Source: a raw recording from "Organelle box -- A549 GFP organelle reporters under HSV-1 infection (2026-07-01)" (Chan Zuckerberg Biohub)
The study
Live A549 human lung adenocarcinoma cells, each well carrying one GFP-tagged organelle marker, are left uninfected or infected with mCherry-tagged herpes simplex virus 1 (HSV-1) and imaged on a spinning-disk confocal. For this marker there are 16 infected fields (well B4) and 9 uninfected fields (well A4); fields of one well may overlap and are not independent replicates.

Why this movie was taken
It is one infected field (well B4, MOI 3) of that collection, not chosen for what it shows. Four panels show the same field: top left, GFP-tagged ACTB (actin cytoskeleton), the archive's maximum projection, which may not span the full cell depth; top right, label-free phase, one plane; bottom left, the virus's mCherry, which fills infected cells, one plane; bottom right, Hoechst (DNA), one plane. Seven frames, at 0, 3, 6, 9, 12, 15 and 18 h after virus was added; 0.351 µm per pixel. Cells can move, divide or detach unseen between frames. Fluorescence is reduced in size, shown at gamma 0.7 with fixed contrast, and the brightest parts can saturate. Bleaching, drift and focus are not corrected.

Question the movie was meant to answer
What, if anything, changes in the actin marker, cell shape, viral mCherry signal and nuclei over 18 h after virus is added, and when?

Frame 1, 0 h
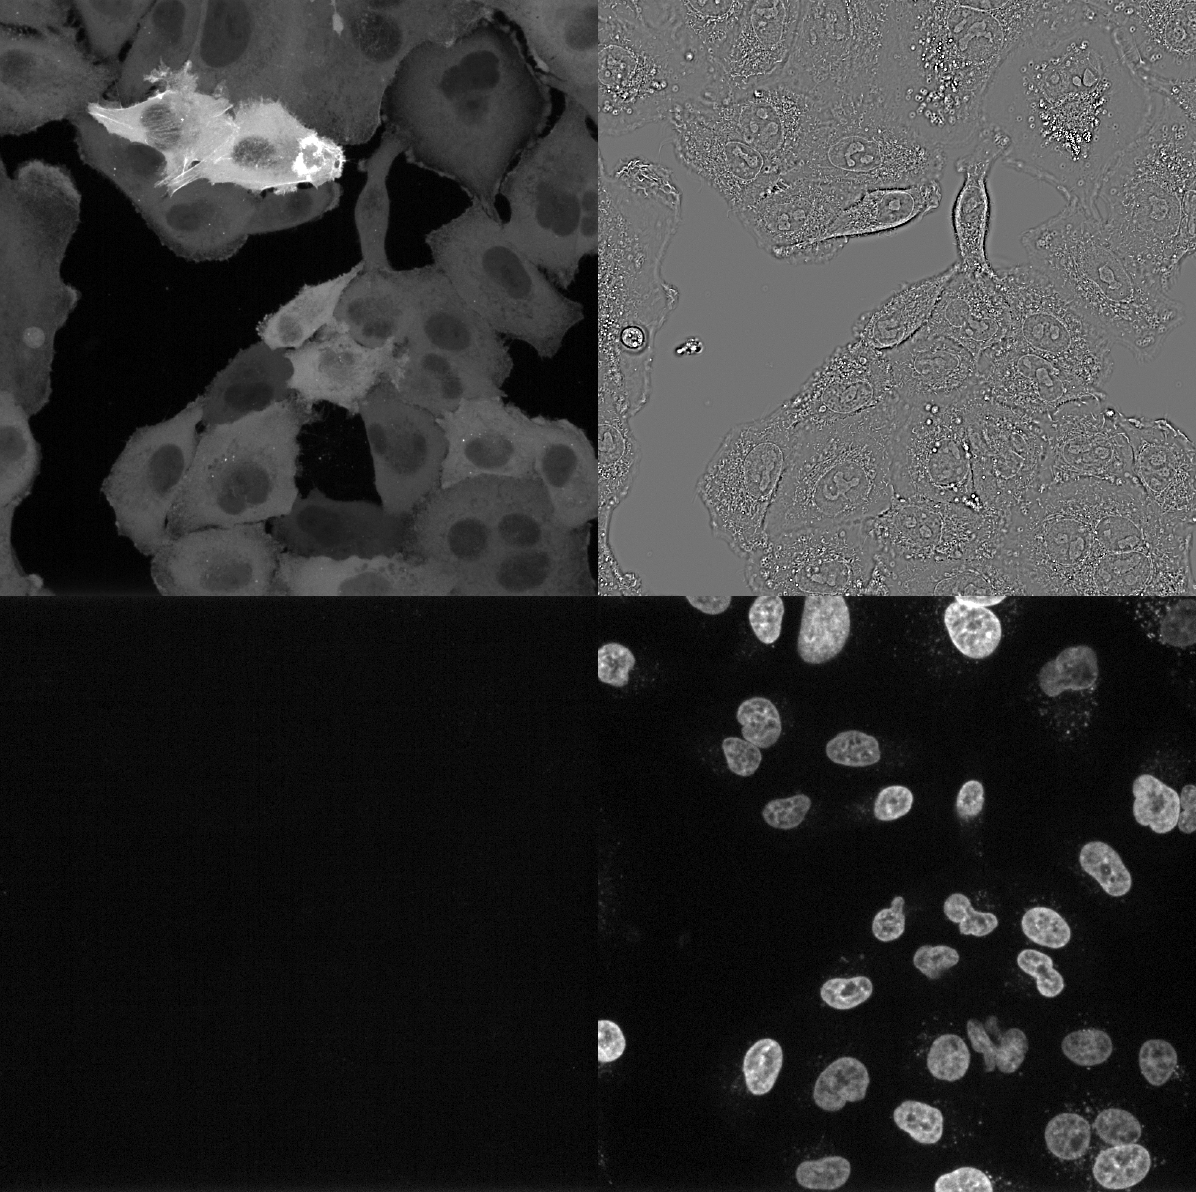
These A549 cells are a flat lung epithelial-like sheet whose shape depends on actin, a protein that cycles between soluble monomers and filaments packed into cortex, stress fibres and protrusions. HSV-1 is about to test that system. From other work, its capsids travel along microtubules to the nucleus, where viral genes are expressed and DNA is copied in compartments that push host chromatin aside, and cells commonly round up later.

At 0 h the cells look uninfected. No cell shows mCherry above background, as expected before the virus has had time to express its genes; this does not tell us which cells have taken up virus. The cells are spread in islands around bare substrate, with thin margins and granular cytoplasm around the nucleus. ACTB-GFP is mostly a diffuse cytoplasmic haze that leaves the nuclei darker, probably largely monomer plus fine unresolved filaments. Edges carry small spikes, and a few much brighter cells show fibres and ruffles, so tagged-actin level differs widely between cells and brightness alone cannot rank their filament content.

Hoechst shows textured chromatin with dark nucleolar gaps, matching nucleoli in phase. Several nuclei are already lobed or pinched and some cells hold more than one, so irregular nuclear shape is a baseline trait here, not a viral effect.

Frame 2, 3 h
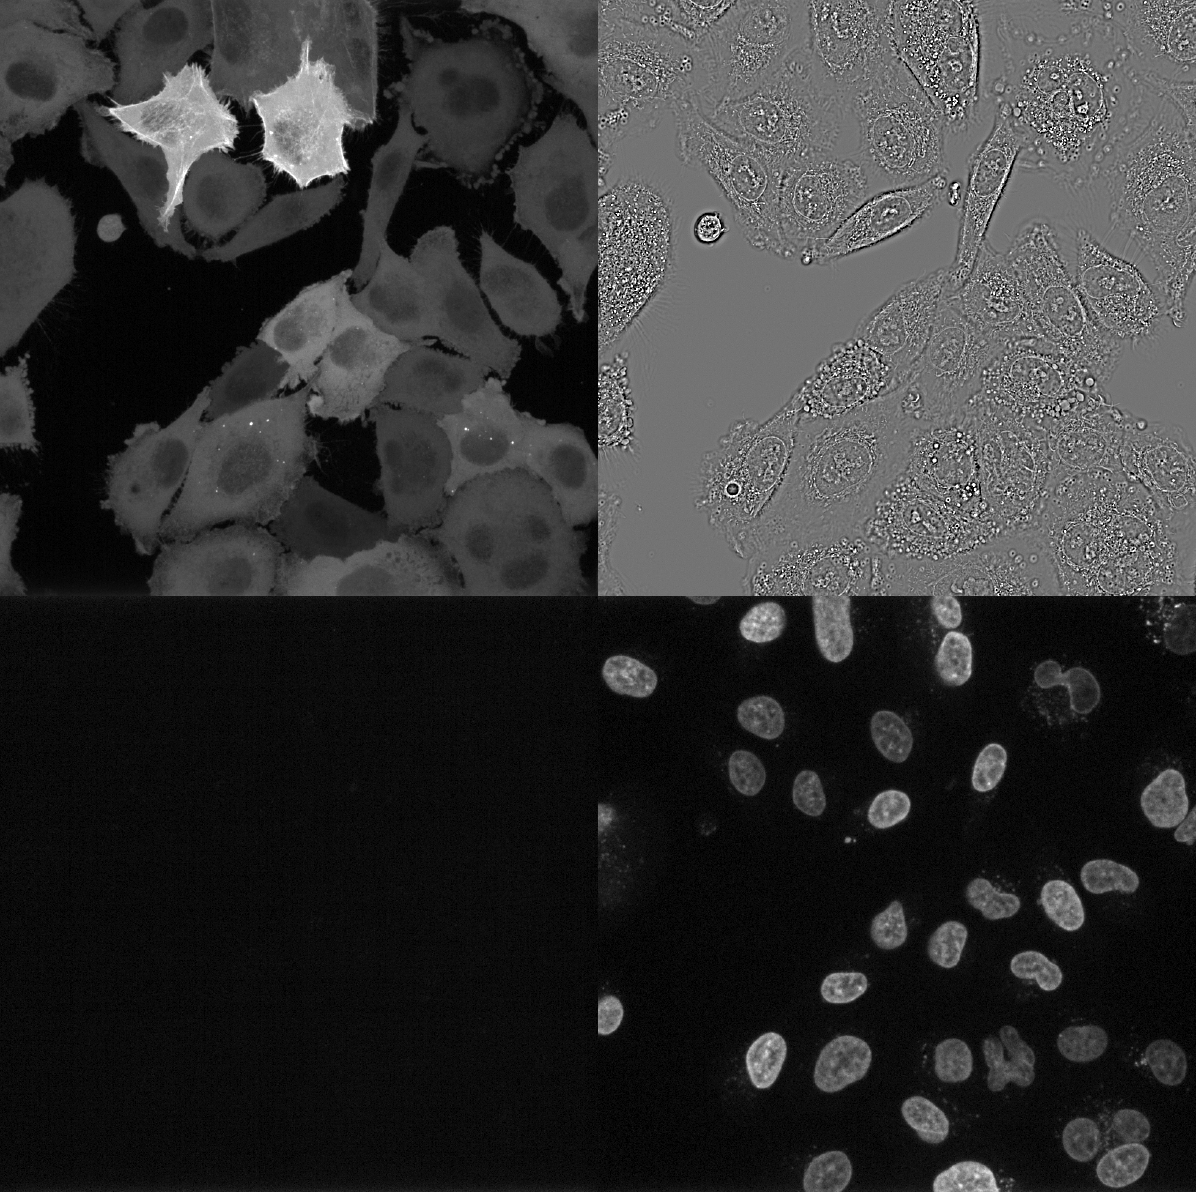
The sheet begins to pull in before any cell shows mCherry above background. Several cells draw in their thin margins: the large cell beside the bare substrate now has a compact, thicker, granular body fringed with fine ACTB-GFP-bearing fibres, probably retraction fibres left as the edge pulls back from its adhesions. The brightest ACTB cells have separated into spiky, angular bodies, while many neighbours stay flat and diffuse. Cell cover falls from about 75% to 70% of the field, whereas three uninfected fields gained cover over the same hours, so ordinary motility alone is an unlikely cause; an early response to virus is plausible but unproven.

The cell with the bilobed nucleus is now edged with small blebs, suggesting local failure of cortex-membrane attachment. That nucleus shows a Hoechst rim about 1.6 times brighter than its interior; the two were equal at 0 h, and rims this strong are rare in uninfected nuclei. Chromatin looks finer-textured in many other nuclei, with less obvious nucleolar gaps, and Hoechst dims more than in uninfected fields. Early chromatin reorganisation could do this, though focus may contribute.

Missing mCherry does not exclude infection: early viral genes may already be active while the reporter remains too scarce or immature to detect.

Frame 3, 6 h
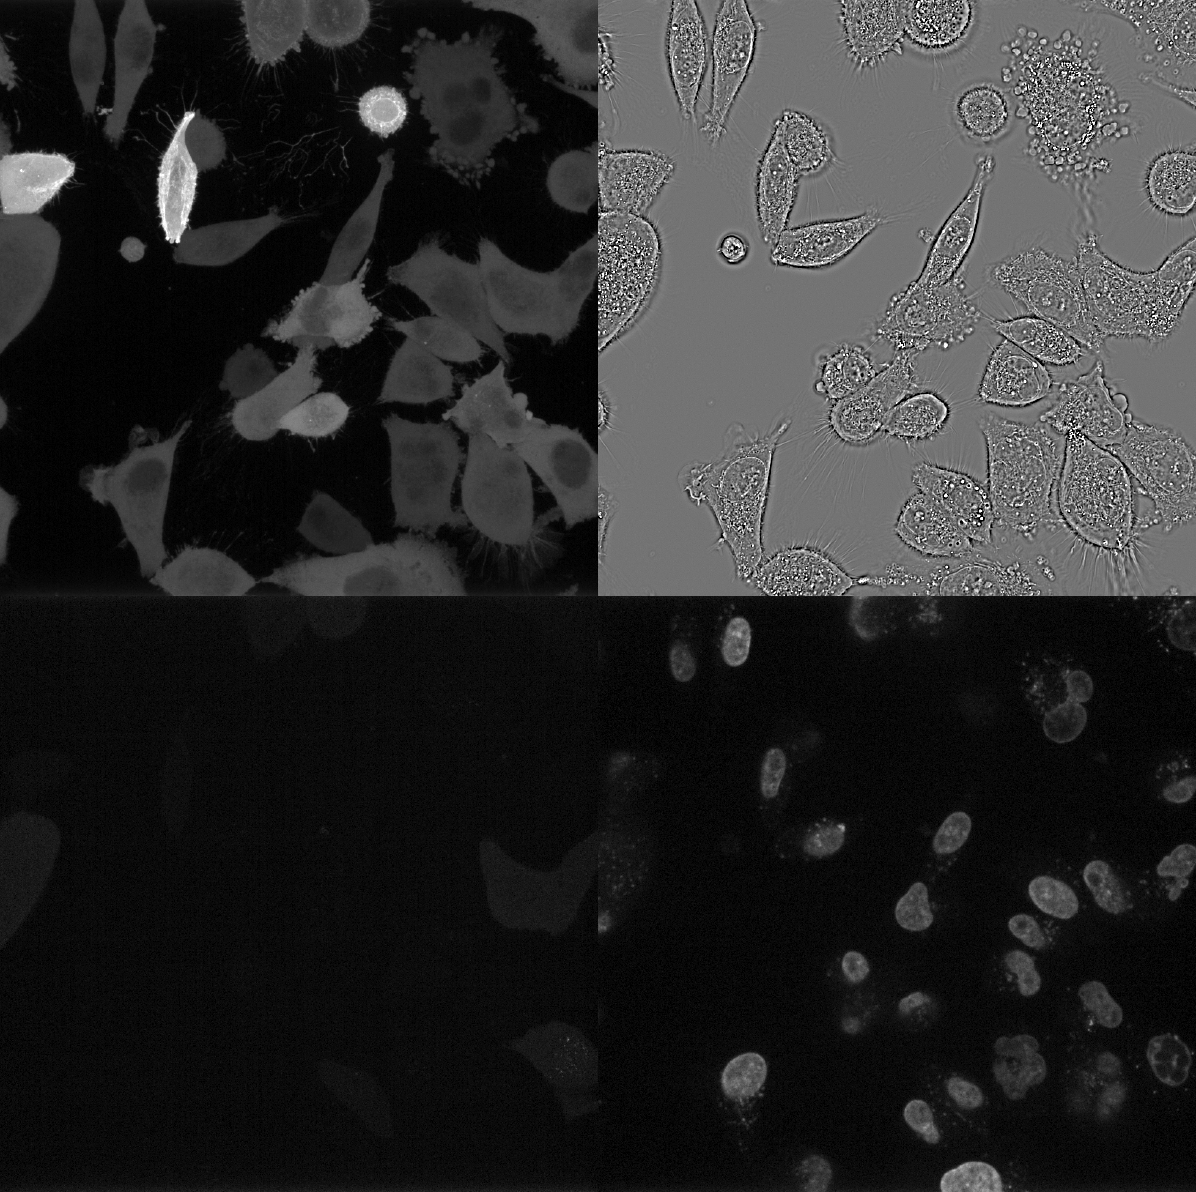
The sheet is coming apart as cells retract, and the first viral expression becomes detectable. Most cells have lost their thin, flat margins and become compact, spindle-shaped or round, so cell cover falls from about 70% to 42% of the field. Uninfected fields keep spreading over these hours, which links the retraction to the infected well. Branched ACTB-GFP strands remain where a bright spiky cell stood at 3 h, probably retraction fibres left when contraction outpaced release of adhesions. Cell bodies keep a diffuse ACTB signal, so actin is not emptied from them, but the projection cannot say whether filaments were rebuilt or taken apart. The cell with the bilobed, rimmed nucleus has contracted and its blebs are larger; a few neighbours also bleb.

Weak mCherry fills a handful of cells. It is stronger in some cells with dim ACTB than in the brightest ones, which argues against GFP bleed-through. Many retracted cells still lack it, so shape change is more widespread than detectable reporter. One mCherry-positive cell already carries a cluster of mCherry puncta, and its nucleus now has Hoechst confined to a rim and strands around dark areas, consistent with viral replication compartments displacing chromatin. Several other nuclei are blurred, probably because rounding lifted them out of plane.

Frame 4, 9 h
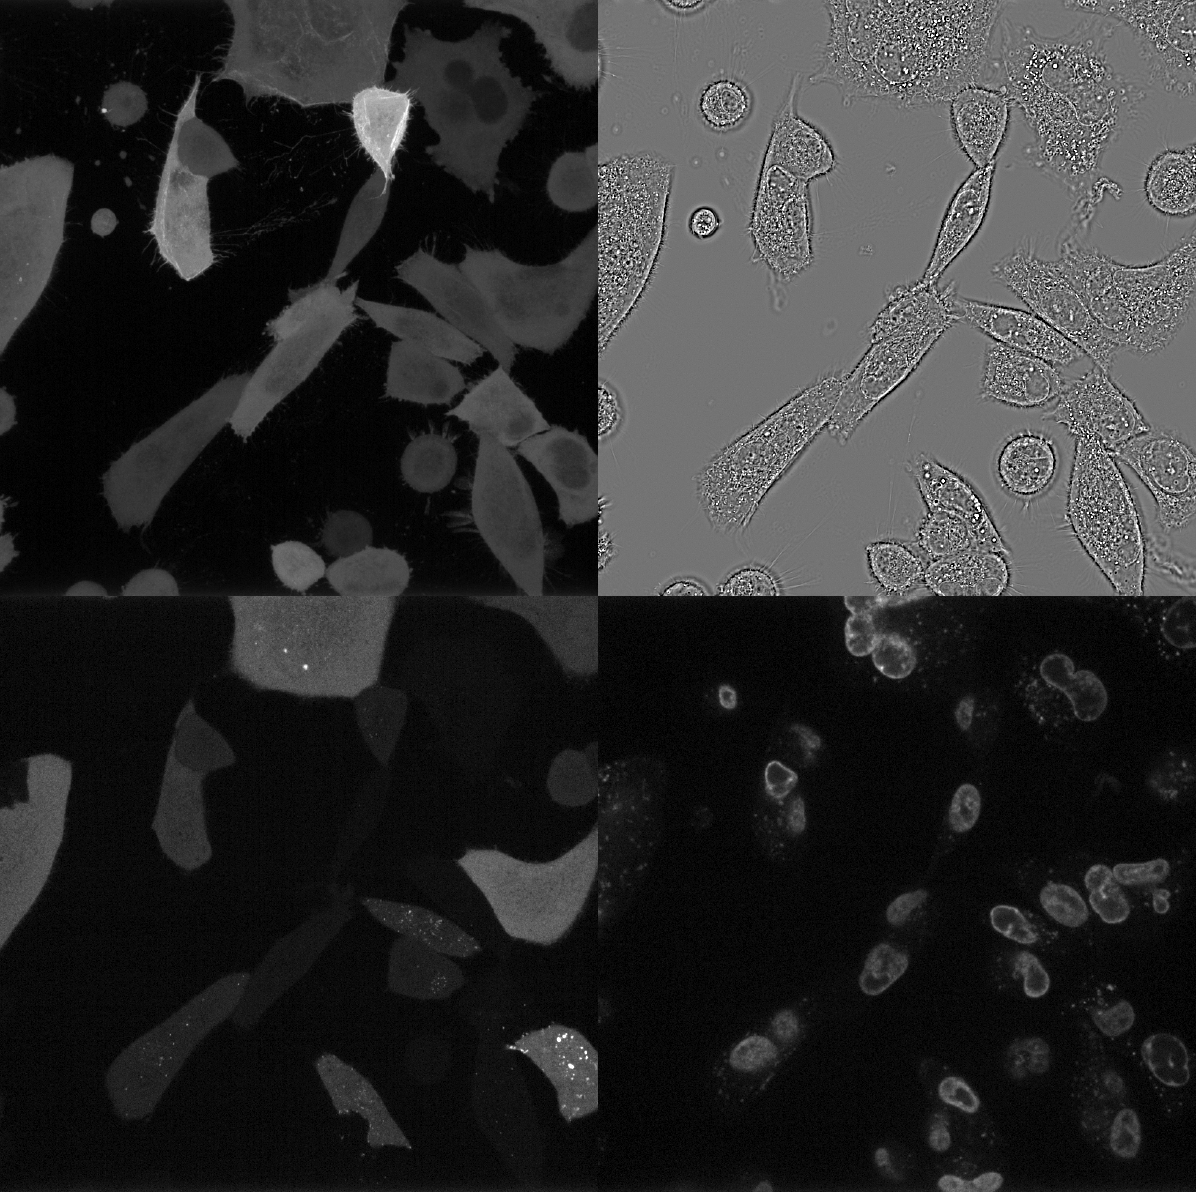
Viral expression is accelerating, but unevenly from cell to cell. mCherry has risen strongly in several large cells and more weakly in many others, while some remain near background, probably reflecting differences in viral dose or timing. Bright mCherry puncta, confined to one obvious cell at 6 h, now appear in several, and remain brightest in that cell with the rimmed, dark-centred nucleus. They could be reporter clustered in vesicles or viral assemblies, which this resolution cannot separate. Hoechst rims around dim interiors are now more common, supporting chromatin displacement by replication compartments.

Retraction is reversing in individual cells, but not yet across the field, where cell cover stays near 40%. Where two rounded cells with unequal mCherry stood at the field's edge, there is now one broad, flat body with at least three nuclei and even ACTB and mCherry, formed by respreading, fusion or both. The cell with the bilobed nucleus has lost its blebs and spread into an angular shape, still with little mCherry, and the bright round ACTB cell is now teardrop-shaped and spiky. Elsewhere cells are elongated, while others remain round. The strongest mCherry cells are largely flat, so high reporter does not yet mean rounding. ACTB-GFP remains throughout the cytoplasm; the bright spindle dimmed as it widened, probably because it thinned.

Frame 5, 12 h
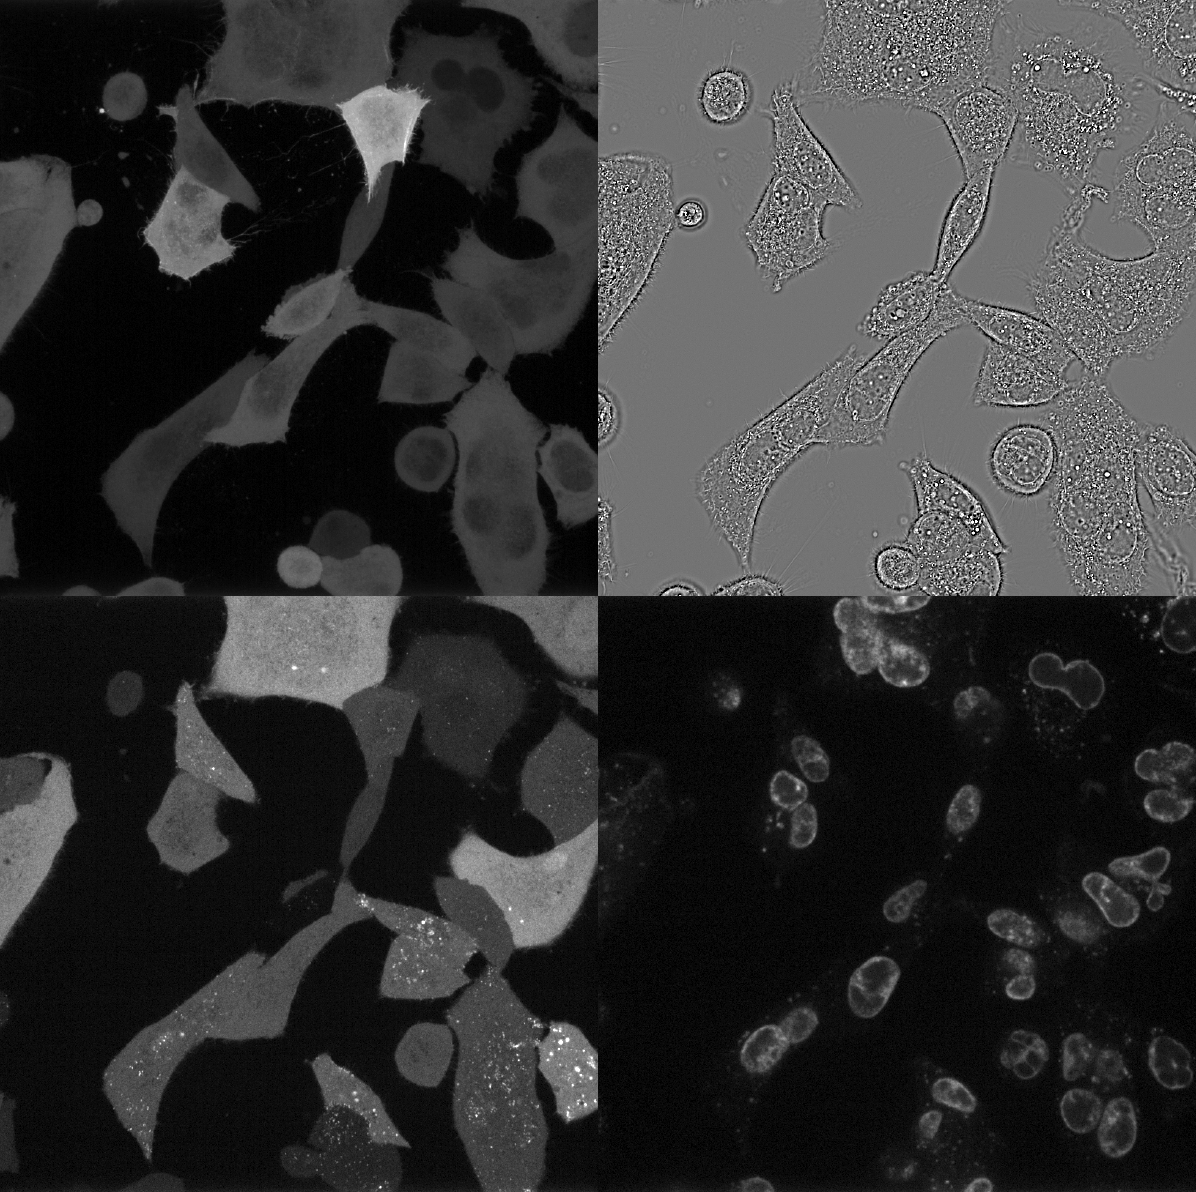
Viral expression has now reached almost the whole field, rising from about half of the cell-covered area at 9 h to 97%. Cells near background at 9 h, including the bilobed-nucleus cell and the thin spindle, now fill with mCherry, so many were lagging rather than uninfected. One compact, ACTB-bright cell still shows little. Puncta have multiplied about threefold, perhaps as viral products or reporter accumulate in membrane compartments, though their identity remains open.

Nuclei are following the same course: more show Hoechst rims and strands around smooth dark areas, including one in the central chain that was textured at 9 h and whose outline has grown from roughly 220 to 300 µm². Expanding replication compartments probably displace the chromatin.

Most infected cells stay spread, and some broaden. Beside the puncta-rich cell, an angular cell and a spindle that had different ACTB levels and a sharp border at 9 h now appear as one broad body with four nuclei and no border in ACTB or mCherry. Virus-driven fusion fits this best, although overlap cannot be excluded from one time point. Fusion need not explain all four nuclei, because the spindle comes from a cell that already held three at 0 h. ACTB is largely diffuse, with edge spikes persisting; fine fibres in the large flat cell are less distinct.

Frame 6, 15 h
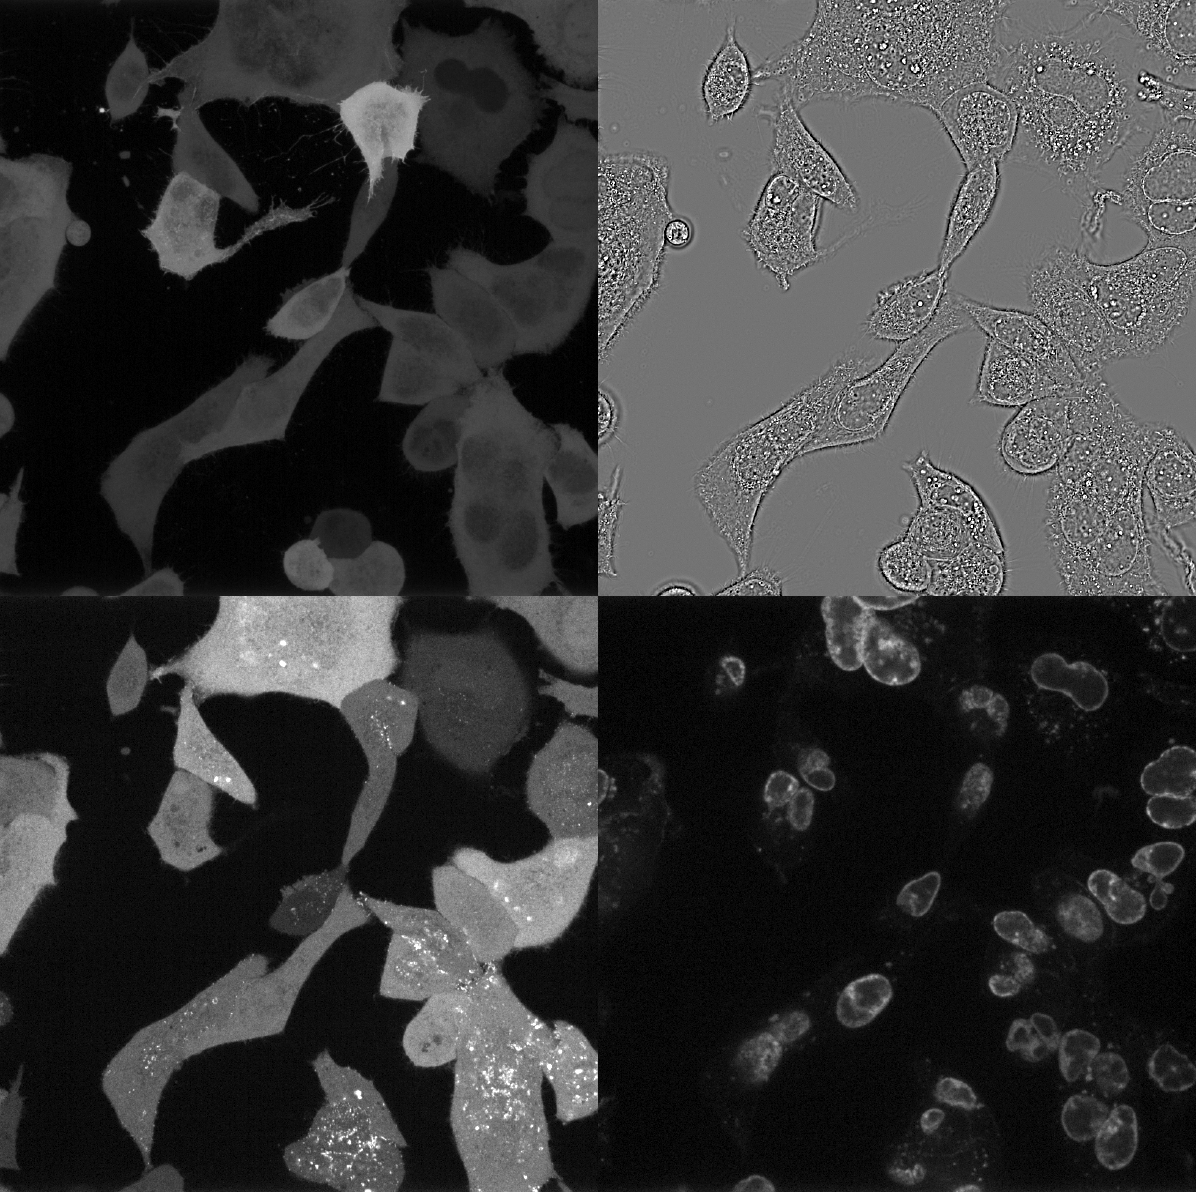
Infection has moved from filling cells with reporter to building up late-looking structures. The last laggard, the compact ACTB-bright cell, now carries mCherry with puncta, and its nucleus has enlarged by about a quarter and gained a Hoechst rim around a dim interior. Puncta are no more numerous than at 12 h, but they are coarser and crowd the multinucleate body and its neighbours, including at their contacts. In epithelia, HSV-1 particles are sorted to cell junctions for spread (PMC7503644), but here these could equally be vesicles. Dark mCherry-excluding spots in two cells are probably vacuoles.

Actin remains motile despite this load. An isolated rounded cell has respread into a spindle, and the angular cell has sent a long, branched ACTB-bearing process over bare substrate. The process follows a trail of fine retraction fibres already there at 9 and 12 h, when the cell body ended well short of it, so it probably grew out along them.

The four-nucleus body still shows no internal border, strengthening the case for fusion. The lower elongated pair does not share this: its right-hand cell keeps about 1.5 times the ACTB of its partner across a visible edge, so those cells probably overlap or touch. The teardrop and spindle also share similar mCherry but keep sharply different ACTB, so matching mCherry alone is no proof. The brightest ACTB cells dimmed, perhaps through bleaching, thinning or reduced host synthesis.

